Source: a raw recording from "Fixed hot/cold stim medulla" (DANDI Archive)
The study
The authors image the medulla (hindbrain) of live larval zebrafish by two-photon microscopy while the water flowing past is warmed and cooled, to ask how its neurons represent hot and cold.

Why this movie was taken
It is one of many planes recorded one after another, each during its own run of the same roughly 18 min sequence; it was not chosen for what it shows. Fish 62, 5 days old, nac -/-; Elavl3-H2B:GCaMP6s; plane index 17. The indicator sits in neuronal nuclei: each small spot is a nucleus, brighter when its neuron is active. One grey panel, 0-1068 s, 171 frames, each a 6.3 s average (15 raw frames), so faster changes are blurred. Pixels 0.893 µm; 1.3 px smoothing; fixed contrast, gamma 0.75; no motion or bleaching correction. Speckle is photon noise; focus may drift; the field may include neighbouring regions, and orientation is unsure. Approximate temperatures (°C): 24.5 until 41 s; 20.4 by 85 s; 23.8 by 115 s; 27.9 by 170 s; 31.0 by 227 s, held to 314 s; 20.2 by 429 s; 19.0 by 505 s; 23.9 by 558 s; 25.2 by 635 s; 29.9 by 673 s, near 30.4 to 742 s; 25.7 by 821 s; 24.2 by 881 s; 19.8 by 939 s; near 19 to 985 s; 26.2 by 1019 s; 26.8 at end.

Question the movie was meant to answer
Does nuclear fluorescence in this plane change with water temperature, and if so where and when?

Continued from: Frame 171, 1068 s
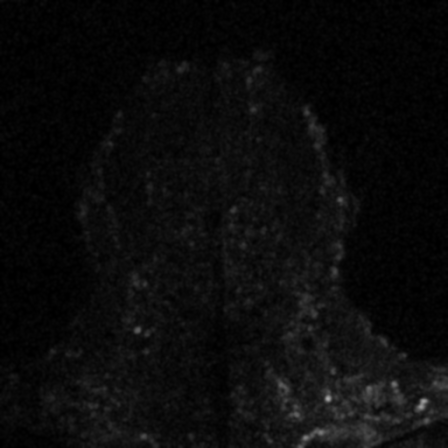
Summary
Medullary neurons receive temperature signals that, from other work, begin in trigeminal endings in the skin. Sustained firing raises nuclear calcium and brightens H2B-GCaMP6s. Most neurons stayed dim, with activity scattered among single nuclei. The dense cluster in the brighter broad end was recruited in each cooling, near 24 °C: at 50 s, from 390 to 402 s, and at 885 s. In the first and third it stayed raised until rewarming began (85 and 985 s) and was lost within about 15 s, while the water was still near 21 °C, so these cells adapt only partly.

The largest event began with a movement-like smear at 415 s. Neurons on both sides brightened about sevenfold, peaked at 427 s, lost half of that by about 450 s and were back near their earlier level by 490 s, all while the water stayed cold. A few nuclei brightened late, as the rest cleared. For the next few minutes the cluster stayed up to about a third or more dimmer than before, recovering from about 740 s. This resembles a prolonged discharge or depolarization followed by depressed activity. A few nuclei toward the narrow end were bright during both heat holds, more weakly in the second. Shifts of the plane limit many comparisons.

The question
Yes, for one population. The dense cluster brightened each time the water cooled through about 24 °C, and switched off at the start of rewarming rather than at a fixed temperature, so it probably combines cold level with direction of change. Its weaker partner in the other half followed in part. In the neighbouring plane of the same fish, recorded in its own run, the cluster rose in all three coolings, sagged during the cold and fell on rewarming, so movement in this run cannot explain it. Small nuclei toward the narrow end are weaker heat candidates (258-302 s, fewer at 697-766 s), and bilateral midline pulses in the first heating (226-282 s) look linked to movement. The event at 415-490 s is not cold coding: it occurred in one of three coolings, faded in deeper cold, and was absent from the three other planes of this fish that were compared.

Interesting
1. Discharge at 415-427 s: the abrupt bilateral rise could be a seizure-like event, spreading depolarization or intense struggle. I am fairly confident that calcium rose widely, but unsure of the cause. Stronger cooling, to 11 °C, can raise hindbrain calcium in larvae (PMC8996001), yet another fish in this dataset had two such events, one just after cooling from heat began and one in steady heat, so cold is not required. Faster volumetric imaging with tail tracking and electrical recording would separate these, and many repeats would show whether temperature changes promote them.

2. Late and lasting effects: a midline pair and a nucleus at the lateral margin brightened for 20 to 30 s while neighbours cleared, then faded by about 530 s. The cluster was then depressed for minutes, as reported after induced seizures (PMC13550772). Confidence is moderate, because focus changed. Drift-corrected volumes with a calcium-independent nuclear marker would test this.

3. Asymmetric cluster recruitment: the rise was stronger on one side, markedly so at 885-905 s. Sidedness could reflect uneven sensory input, but a tilted plane is more likely. Matched volumes from both halves, across several fish and with the mounting reversed, would decide.

